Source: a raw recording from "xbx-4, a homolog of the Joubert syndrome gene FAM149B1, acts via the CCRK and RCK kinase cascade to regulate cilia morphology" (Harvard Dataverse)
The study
The authors study XBX-4, the worm homolog of the Joubert syndrome protein FAM149B1, in sensory cilia. They film GFP-tagged XBX-4 in live wild-type worms and dyf-18 mutants (DYF-18 is the worm CCRK kinase), in AWA, amphid and phasmid neurons.

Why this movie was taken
It is one of many time-lapses collected for making kymographs and measuring particle velocities. The deposit includes recordings used for kymographs and others filed as not moving or discarded, so movement should not be assumed. This one shows the tail of a wild-type worm at the phasmid cilia. Grey is XBX-4::GFP, expressed from the xbx-4 promoter (promoter and tag order inferred from the file name); dendrites and tissue autofluorescence may also appear. Single plane, one channel (488 nm), 267 frames 0.301 s apart, 0 to 80.0 s; 512 x 512 px, 0.133 µm per pixel. No stimulus is recorded; age, immobilisation and body orientation are unknown. Light smoothing, fixed contrast with gamma 0.5 (brightest spots may clip), no bleach correction. The stack was probably motion-aligned before deposit: shifting black edges and whole-image jumps or rotations can be artefacts.

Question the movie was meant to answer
How is XBX-4::GFP distributed in wild-type phasmid cilia, and does any of it move along them, in which direction and how fast?

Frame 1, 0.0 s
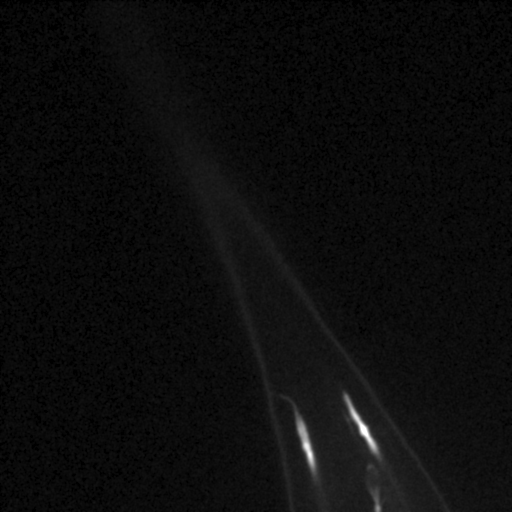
The phasmids are paired sensory organs in the worm's tail, each housing the cilia of two neurons, PHA and PHB. Their dendrites run toward the tail tip and end in cilia that reach the outside through a cuticular pore. From other work, each cilium has a doublet-microtubule middle segment and a thinner singlet distal segment, built by intraflagellar transport: in phasmid middle segments kinesin-II and OSM-3 together carry cargo outward at about 0.8 µm/s, OSM-3 alone reaches about 1.2 µm/s distally, and dynein returns it at about 1.3 µm/s [PMC3112216]. This recording asks whether XBX-4, a Joubert-syndrome protein homolog studied here alongside the CCRK kinase DYF-18, travels that way.

XBX-4::GFP is already strongly concentrated in what are probably the left and right ciliary bundles, each with a bright stretch roughly 7–9 µm long, while the dendrites leading in from the body are faint. Phasmid cilia are about 7–8 µm long [PMC9300729, PMC11043347], so these stretches could hold most of a cilium or two staggered ones. One bundle tapers into a dim, curved end reaching toward the cuticle, probably its distal segments at the pore, which places the tips toward the tail. XBX-4 looks enriched more proximally and sparse there, although overlapping cilia or focus could contribute. The looped structure nearby is unidentified, perhaps autofluorescent. A single frame cannot reveal transport.

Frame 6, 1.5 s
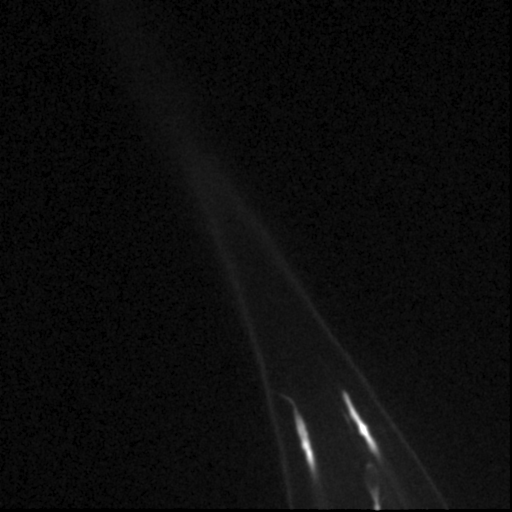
XBX-4 keeps essentially the same distribution over these 1.5 s. The thickened, brightest zone partway along each ciliary bundle stays at the same place relative to its ends, and the dim, curved probable distal segment stays faint. At typical kinesin-II-driven speeds, known from other work, a particle would have advanced about 1 µm, enough to notice if it stood out, yet I cannot follow any discrete XBX-4 particle in either direction.

The persistent bright zones therefore behave like a retained pool rather than a moving train. They could mark XBX-4 held on axonemes or near a ciliary base, or simply the place where the PHA and PHB cilia overlap. Continuous traffic could still be hidden within this dense signal, especially where it clips, so this short interval does not rule out transport. The nearby loop shifts slightly relative to the cilia, probably through small tissue movement or focus change rather than XBX-4 transport.

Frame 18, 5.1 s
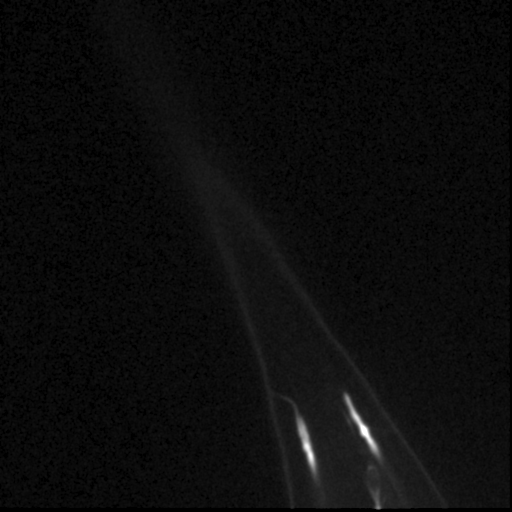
XBX-4 shows its first faint sign of outward movement on top of a stable pool. The brightest swelling stays about 5 µm from its cilium's visible distal end, as a bound or steadily replenished pool would. Between the swelling and that end, however, a weak band only a few percent brighter than its surroundings moves about 1 µm tailward, at roughly 0.4 µm/s, with a dimmer gap moving the same way ahead of it. That is closer to kinesin-II alone, about 0.5 µm/s in other work [PMC3112216], than to the two kinesins together. One faint band is weak evidence, and nothing comparable can be followed back toward the body.

The thin, curved probable distal segment stays dim but traceable toward the cuticle, consistent with a little XBX-4 extending close to the pore. I would not read its small brightness change as XBX-4 arriving there, because no band can be followed along it. Focus on this bent segment or weak exchange could both cause it.

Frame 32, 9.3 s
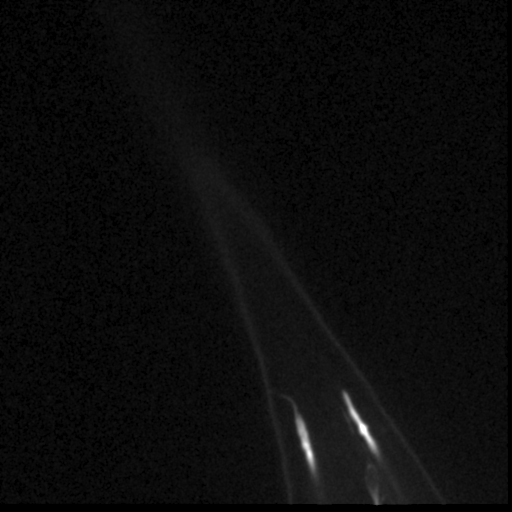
XBX-4 still sits mainly in a steady pool in both ciliary bundles. The swelling keeps its distance from the distal end over 4.2 s, although a kinesin-driven train would have covered 2–3 µm. The faint band seen just beyond the swelling now creeps outward by only about half a micrometre, too weak and uneven to give a reliable speed. It could be a slow or pausing train, or two weak ones that merge.

In the other bundle, the bright bodyward half contains two adjacent peaks about 1 µm apart, and neither changes place. The curved, probable distal segment again fades just short of the cuticle, without any visible particle leaving it. A faint strand beside the swollen bundle could be a second cilium partly out of plane. Most detectable XBX-4 therefore stays put over seconds, with at most weak outward movement superimposed.

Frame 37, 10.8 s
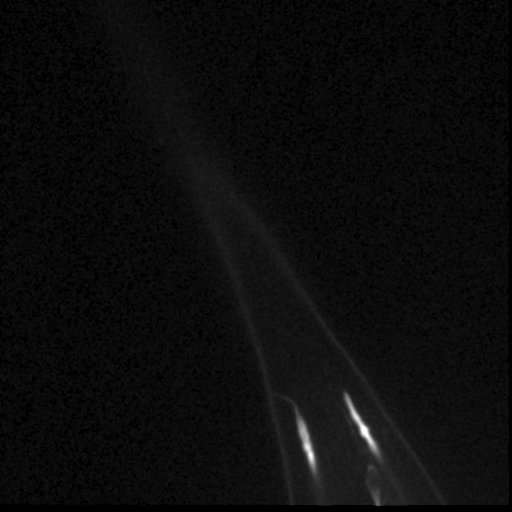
XBX-4 now moves outward more clearly along the distal part of the swollen bundle. A band about 5% brighter than its surroundings, halfway between the swelling and the visible distal end, advances about 1 µm tailward in 1.5 s. That speed, about 0.7 µm/s, is close to the 0.8 µm/s of trains carried by kinesin-II and OSM-3 together in phasmid middle segments [PMC3112216], so intraflagellar transport is a likely cause, although no motor is labelled here. It is easy to miss against the much brighter steady signal.

The pool beneath it stays in place. The two peaks in the bundle with the curved tip remain about 1 µm apart, and both peaks, the swelling and the cilium ends all shift together by about a quarter of a micrometre, so the tissue or its alignment moved. The peaks could be corresponding zones of staggered PHA and PHB cilia, though this is a guess. The probable distal segment still carries a faint XBX-4 signal toward the pore, with no particle advancing or returning along it.

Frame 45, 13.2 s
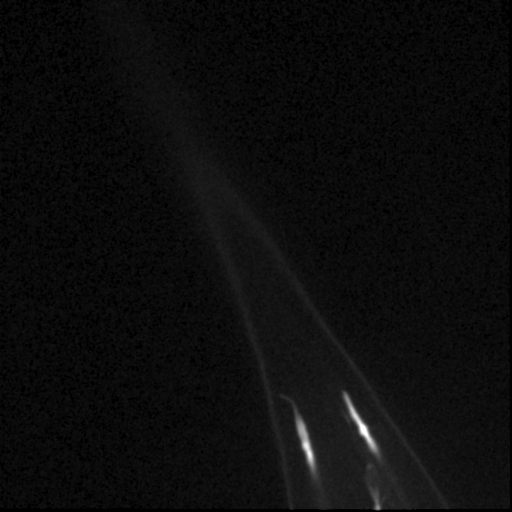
The XBX-4 band in the swollen bundle continues outward over these 2.4 s and fades into the visible distal end, having covered most of the last micrometre. Such a band most simply reports XBX-4 carried along the axoneme, while the swelling behind it stays about 5 µm from the end and the paired peaks in the other bundle keep their spacing. A moving fraction and a stationary pool therefore coexist. No band can be followed back toward the body, but a weak or fast returning fraction could be missed.

The curved, probable distal segment is now a little brighter and ends more distinctly, about 1 µm short of the cuticle, where a fainter trace previously continued. XBX-4 gathering at the tip could look like this, but I see no particle arriving along this segment, so a small local focus change is as likely. The distinct end may be closer to the cilium's true tip, with the earlier faint extension perhaps belonging to a second cilium or the pore channel, though that is a guess.

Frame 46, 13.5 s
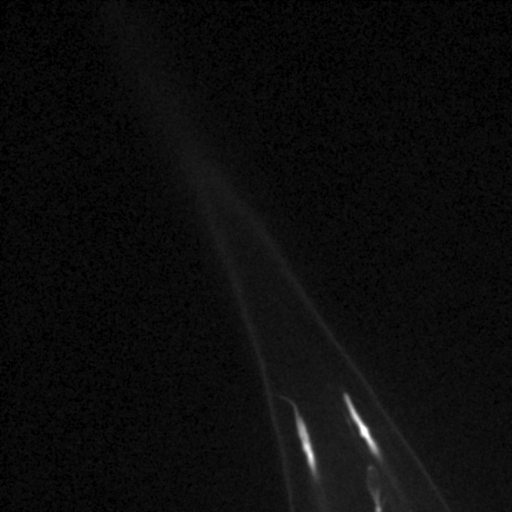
XBX-4 stays in the same steady pool, and 0.3 s is too short to follow the weak outward bands. The whole tail shifts by about 0.2 µm toward the body. That is close to a dynein-sized step, but the swelling and the tip of its cilium move together, so this shift is not XBX-4 travelling along the axoneme.

The curved, probable distal segment is more informative. It dims slightly, while a very faint trace again reaches the cuticle, about 1 µm beyond its previous distinct end. Covering that gap in one frame would need more than 3 µm/s, well above IFT speeds known from other work. Free diffusion could be that fast, and a slight change in focus on this bent segment could look the same. My earlier suggestion that the distinct end marked the cilium's true tip is therefore weakened.

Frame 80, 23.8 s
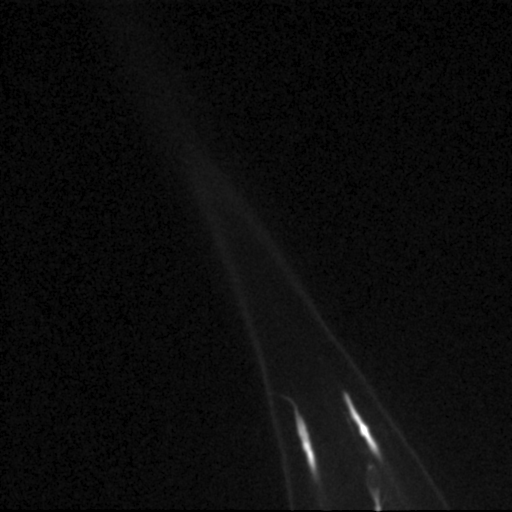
XBX-4 is moving outward in the swollen bundle, and this longer interval makes it clear. A bright band leaves the region just beyond the swelling at about 13 s, creeps the first micrometre at only 0.2 µm/s, then runs the remaining 2.5 µm at about 0.6 µm/s and reaches the visible distal end near 22 s. A second band starts behind it at about 21 s. In other work trains are slow at the ciliary base and speed up as OSM-3 takes over from kinesin-II [PMC7018031, PMC11043347], and XBX-4 would show this profile if it rode such trains. Which motor carries it is not shown.

The bands are only about 5% brighter than their surroundings, so most XBX-4 remains in the steady profile. The swelling is still about 5 µm from its distal end, probably a bound or exchanging pool, and it may lie near the base of a cilium. The other bundle keeps its brighter bodyward half and two peaks, and I can follow no band there. Its curved, probable distal segment stays faint, with neither net accumulation nor a traceable particle. Returning traffic is not evident but could be missed.

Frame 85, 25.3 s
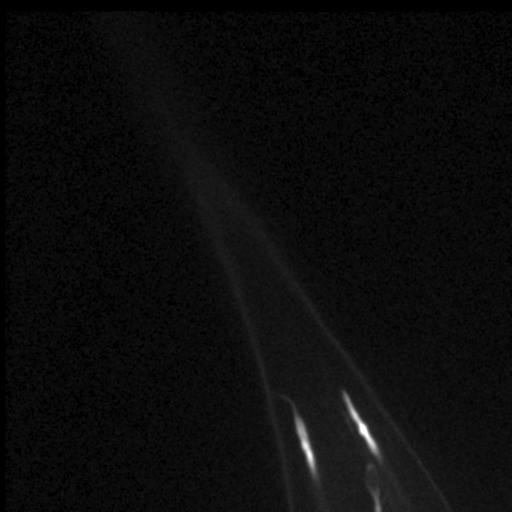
An XBX-4 band continues outward in the swollen bundle, advancing about half a micrometre in 1.5 s while still within 2.5 µm of the swelling. This is slow, about 0.4 µm/s, as kinesin-II-dominated movement is in other work. The swelling itself stays about 5 µm from its cilium's distal end.

The worm's tail then slips by nearly 2 µm within the last 0.3 s, judging from the new blank margin left by alignment. In the same frame both bundles become dimmer toward their tips, by about a tenth, and the bodyward end of the swollen bundle brightens by about a fifth. A change this abrupt, in both bundles at once, is too fast and too coordinated for XBX-4 transport. The tail probably tilted, bringing the bodyward ends into better focus, so brightness along the bundles can no longer be compared directly with earlier times. The two adjacent peaks in the other bundle persist. The thin probable distal segment stays faint, within its usual flicker.

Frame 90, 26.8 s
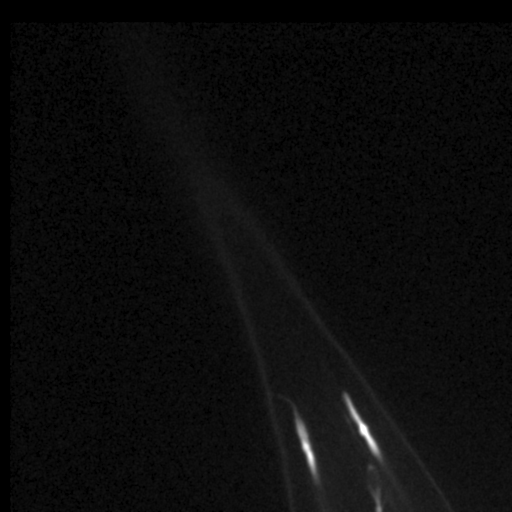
The tail goes on tilting, and the outward-moving XBX-4 band survives it. Over 1.5 s the body drifts about another 1.5 µm, mostly cancelled by the alignment. The bodyward end of the swollen bundle brightens by a further sixth or so, while the distal part of the other bundle fades by a similar fraction. XBX-4 flowing back toward the dendrites could look like this, but both bundles change together and the change began with the sudden slip, so a new focal plane is the better explanation. The faint processes leading bodyward, probably the PHA and PHB dendrites, look slightly clearer for the same reason.

Beneath this, the band in the swollen bundle advances another half micrometre or slightly more toward the distal end, at about 0.4–0.5 µm/s. The swelling and the paired peaks stay close to their positions, so the band is not produced by the whole tail shifting. The thin, probable distal segment is dimmer, again probably through tilt.

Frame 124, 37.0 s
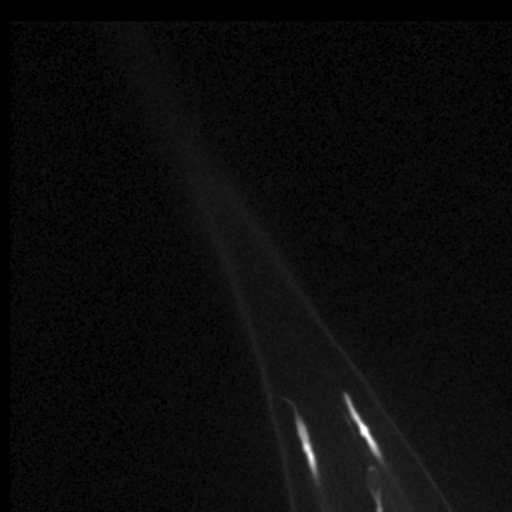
XBX-4 is carried outward in the swollen bundle again. The earlier band nears the visible distal end at about 29 s, and a new one crosses the middle of the stretch beyond the swelling at about 34 s, covering 2 µm in 3.6 s, or 0.55 µm/s. Successive strong bands pass the same point about 7 s apart. The speed lies within the range of kinesin-driven trains in other work, and the direction is from swelling to tip. No band can be followed back.

The swelling stays about 5 µm from its cilium's distal end while these bands leave the region just beyond it, so it is a standing pool and possibly a source. Total signal in the bundles is unchanged since the start, so neither marked bleaching nor net export is evident. The bodyward ends remain brighter than before the tail slipped, so the new tilt persists.

The thin, curved probable distal segment is dimmer than before the slip but can be traced close to the cuticle. Some XBX-4 therefore probably extends to or near the pore, but sparsely compared with the proximal pool.

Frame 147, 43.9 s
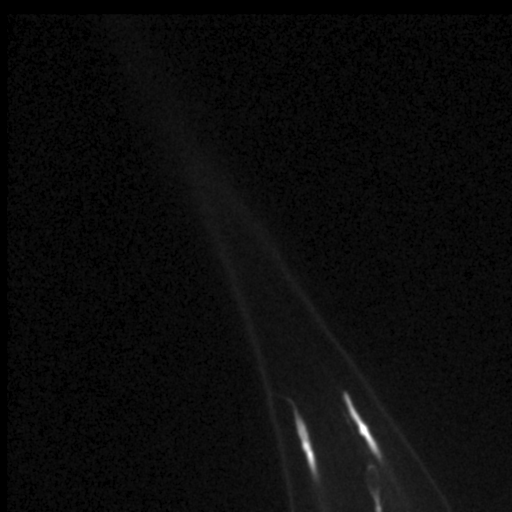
XBX-4 traffic continues in the swollen bundle, but weakly. Over these 6.9 s the fluctuations between the swelling and the distal end still slope outward in time, at kinesin-like speeds, while no single band stands out as the previous ones did. Fewer or smaller loads would look like this, as would slightly poorer focus. The swelling and the roughly 1 µm-spaced peaks in the other bundle keep their places.

The faint strand alongside the swollen bundle also recurs at the same position rather than sliding along it. It is therefore unlikely to be a passing train and is better explained by a fixed structure, possibly a second cilium partly out of plane.

The thin probable distal segment alternately stops just short of the cuticle and reaches it, with no bright front advancing or retreating. Its brightness near the tip wavers over about a second, whereas the adjacent cuticle stays steady, so the change belongs to the segment itself. Weak exchange of XBX-4 or slight movement of this thin end through the focal plane could cause it.

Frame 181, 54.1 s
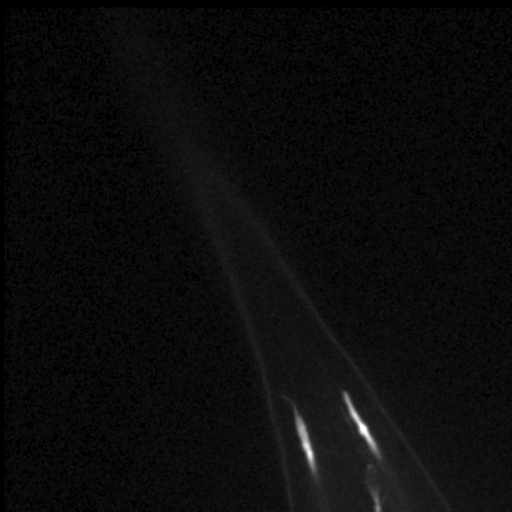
XBX-4 still drifts outward in the swollen bundle, most visibly as a faint band that travels about 1 µm between about 51 and 54 s. At 2–3% above its surroundings it is weaker than the strong bands of 17–36 s, so its speed is only roughly kinesin-like. The swelling keeps its place, and the two peaks in the other bundle remain about 1 µm apart.

The larger change is slow. The bodyward end of the swollen bundle loses nearly a fifth of its brightness over these 10 s, while the distal parts of both bundles recover slightly. The worm's tail is meanwhile sliding back toward its position before the 25.3 s slip, so a reversing tilt explains this more simply than XBX-4 leaving the bodyward end. Bleaching may contribute.

The faint strand beside the swollen bundle stays in place, modestly supporting a second PHA or PHB cilium partly out of plane. The probable distal segment ends distinctly short of the cuticle, as at 13.2 s, and no particle arrives there.

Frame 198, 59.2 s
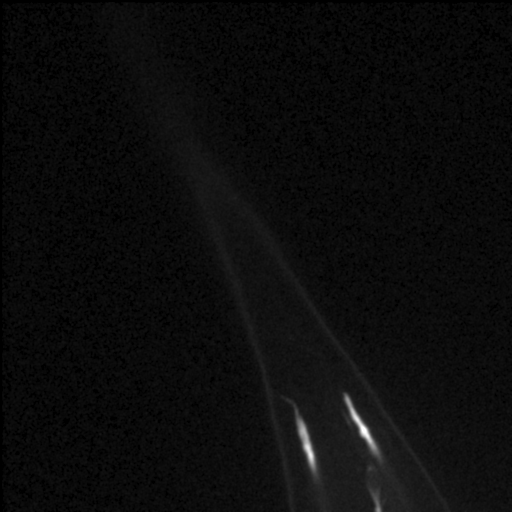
XBX-4 begins another outward run in the swollen bundle. A band detaches from the region just beyond the swelling at about 57 s and moves roughly half a micrometre tailward by 59 s, at only 0.3 µm/s, as slow as earlier bands at the same place. The swelling stays about 5 µm from its cilium's distal end. It, both distal ends and the bend shift together by about a fifth of a micrometre, so that shift is movement of the tail.

The other bundle is still brighter in its bodyward half, but the two halves are becoming more even, and the bodyward end of the swollen bundle continues to dim. The tail is still sliding back, so tilt remains the likely cause.

The probable distal segment briefly reaches the cuticle, then again ends just over 1 µm short. That gap fills within about a second, not too fast for OSM-3, so speed alone cannot exclude delivery. The trace fades without a moving front and leaves no extra XBX-4 behind, so I would not call it transport. The strand beside the swollen bundle stays in place, again fitting a fixed structure.

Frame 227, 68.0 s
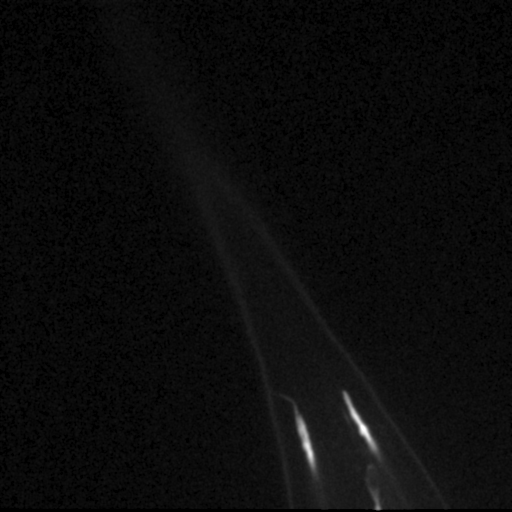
XBX-4 moves outward along the swollen bundle as the latest band covers the next 1.5 µm in 3 s, about 0.5 µm/s, before becoming harder to separate near the visible distal end. A dim gap follows it in the same direction at a similar speed. Bands and gaps travelling together are what irregularly loaded, kinesin-driven trains would produce. The swelling they depart from stays about 5 µm from the distal end.

The other bundle is still brighter in its bodyward half, but less so than at the start, and the bodyward end of the swollen bundle is now about a third dimmer. Both bundles and the bend also shift together by about a quarter of a micrometre. Continued tail tilt, with some bleaching, explains this better than XBX-4 leaving by transport, because both bundles change together as the tail slides.

The probable distal segment reaches the cuticle, falls short, then reaches it again within a few seconds, with no moving front and no lasting gain in XBX-4. Weak exchange, or a sparse distal population shifting in and out of focus, would both fit.

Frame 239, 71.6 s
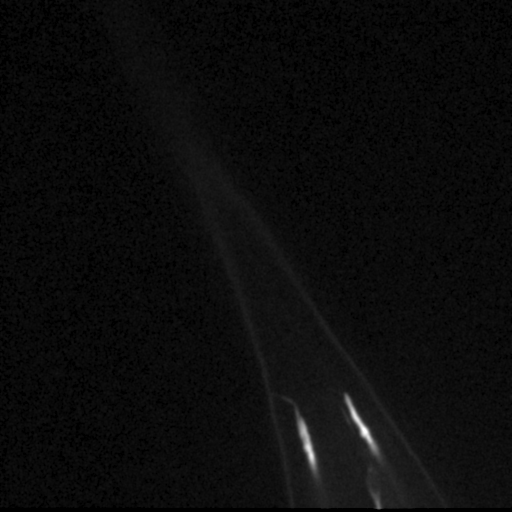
XBX-4 makes another clear outward run in the swollen bundle. A band about 5% brighter than its surroundings moves from about 3 µm to about 2 µm short of the visible distal end between 69.5 and 71.3 s, at about 0.55 µm/s, and is still advancing. Meanwhile the swelling and that distal end shift bodyward together by roughly 0.3 µm. The band moves in the opposite direction to this tissue shift, which is good evidence that XBX-4 is travelling along the axoneme.

The swelling remains about 5 µm from its distal end as a standing pool, and nothing can be followed back from the tip. The curved, probable distal segment of the other bundle remains faintly traceable to the cuticle, with only flicker in its brightness and no advancing front. A fixed, sparse distal population still fits, although weak, unresolved exchange of XBX-4 remains possible.

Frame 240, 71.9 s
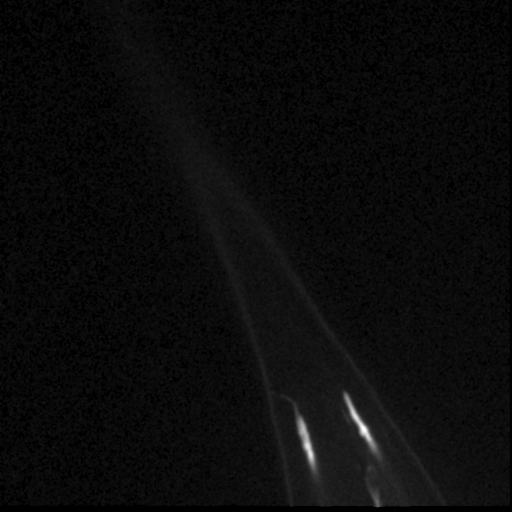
XBX-4 stays in the same steady pool, and 0.3 s is too short to follow the outward band in the swollen bundle, since it would advance only about 0.2 µm. The swelling and its cilium's distal end do shift tailward together by roughly 0.2–0.3 µm, about undoing the bodyward shift over the previous few seconds. A shift of this size could resemble an outward transport step, but the swelling keeps its distance from the tip, so the tissue or its alignment moved.

The curved, probable distal segment is still visible past its bend but becomes fainter just before the cuticle, with no XBX-4 particle leaving it. This is within the usual flicker, and I would not read it as XBX-4 loss.

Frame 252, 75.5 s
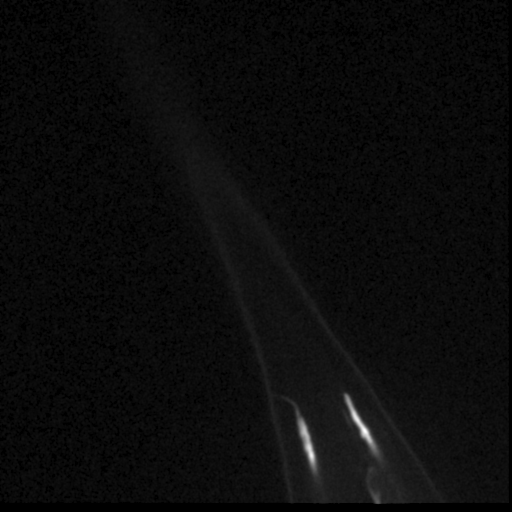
XBX-4 carried along the swollen bundle reaches its visible distal end. The band that set out earlier runs the last 1.5 µm in about 2.5 s, at roughly 0.6 µm/s, and merges with the end near 74.5 s. Bands have tended to move faster here than near the swelling, as trains do in other work when OSM-3 takes over from kinesin-II [PMC7018031], though no motor is seen here. What the XBX-4 does at the tip is unresolved, since no returning band can be followed.

The swelling stays about 5 µm from its distal end, and the whole bundle shifts bodyward by only about 0.2 µm. The other bundle is still brighter in its bodyward half, though less so than early in the recording.

The curved, probable distal segment first ends about 1 µm short of the cuticle, then becomes a smooth arc reaching toward it over the last second or so. OSM-3 could cover that gap in this time, but no particle or front crosses it, and the same trace has come and gone repeatedly. I would not call it delivery.

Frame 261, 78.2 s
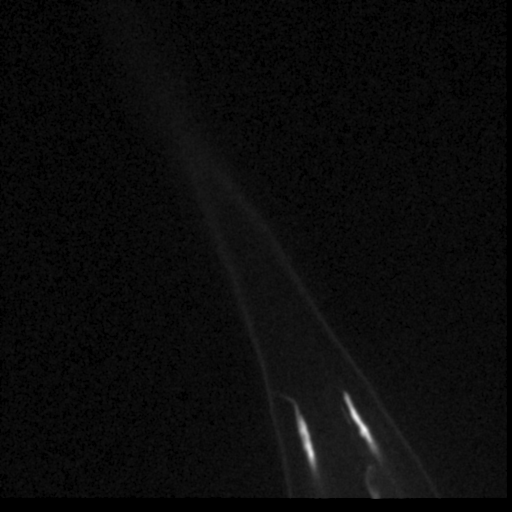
XBX-4 rests mostly in the standing pool in these 2.7 s, and no new band can be followed all the way outward in so short a time. The swelling stays roughly 5 µm from its cilium's distal end, but it has lost about a quarter of its starting brightness, and the bodyward end beyond it about half. The distal part of the same bundle has not dimmed, so bleaching alone cannot explain this. Tilt as the tail keeps sliding is likely to contribute. The faint strand beside the swelling keeps its place.

The curved, probable distal segment reaches toward the cuticle, ends distinctly short of it around 77.0 s, then reaches it again faintly. No front crosses that gap, so this repeats the earlier flicker rather than showing delivery. The two halves of that bundle are now closer in brightness, and a distinct distal peak has appeared beside the older pair, again suggesting tilt.

This wild-type recording therefore shows proximally enriched XBX-4, sparse distal signal, and intermittent outward movement at about 0.55 µm/s in the swollen bundle. It does not show a return journey, which may simply be too faint or fast.

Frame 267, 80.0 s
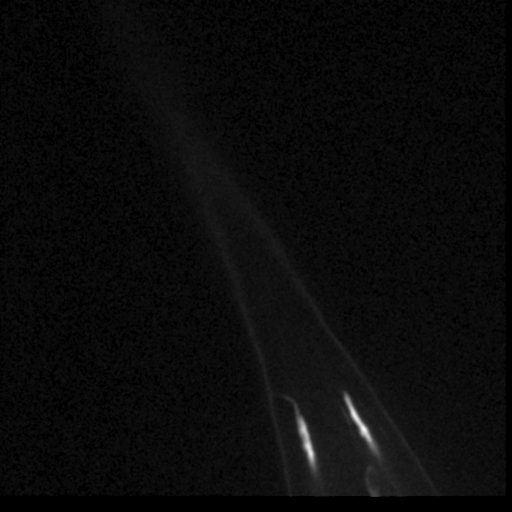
The phasmid cilia end the recording with most XBX-4 still in the standing pool. The swelling remains about 5 µm from its cilium's distal end but is about a quarter dimmer than at the start. The other bundle is still brighter in its bodyward half, though the difference has narrowed from nearly twofold to about a third. Tail tilt and some bleaching are the likely causes. These 1.8 s are too short to follow a complete outward run.

The curved, probable distal segment again ends just over 1 µm short of the cuticle. I see no particle arriving, and this repeats the states at 13.2 and 54.1 s, so I would not read it as XBX-4 building up at a tip.

Over 80 s, this wild-type worm shows two XBX-4 populations in one bundle: a standing pool with a fixed swelling, and weak bands that leave the region just beyond it and move outward, slowly at first (about 0.35 µm/s) and faster near the visible end (about 0.75 µm/s). Intraflagellar transport is the most likely carrier. Photobleaching part of a cilium could test whether the pool feeds this traffic.

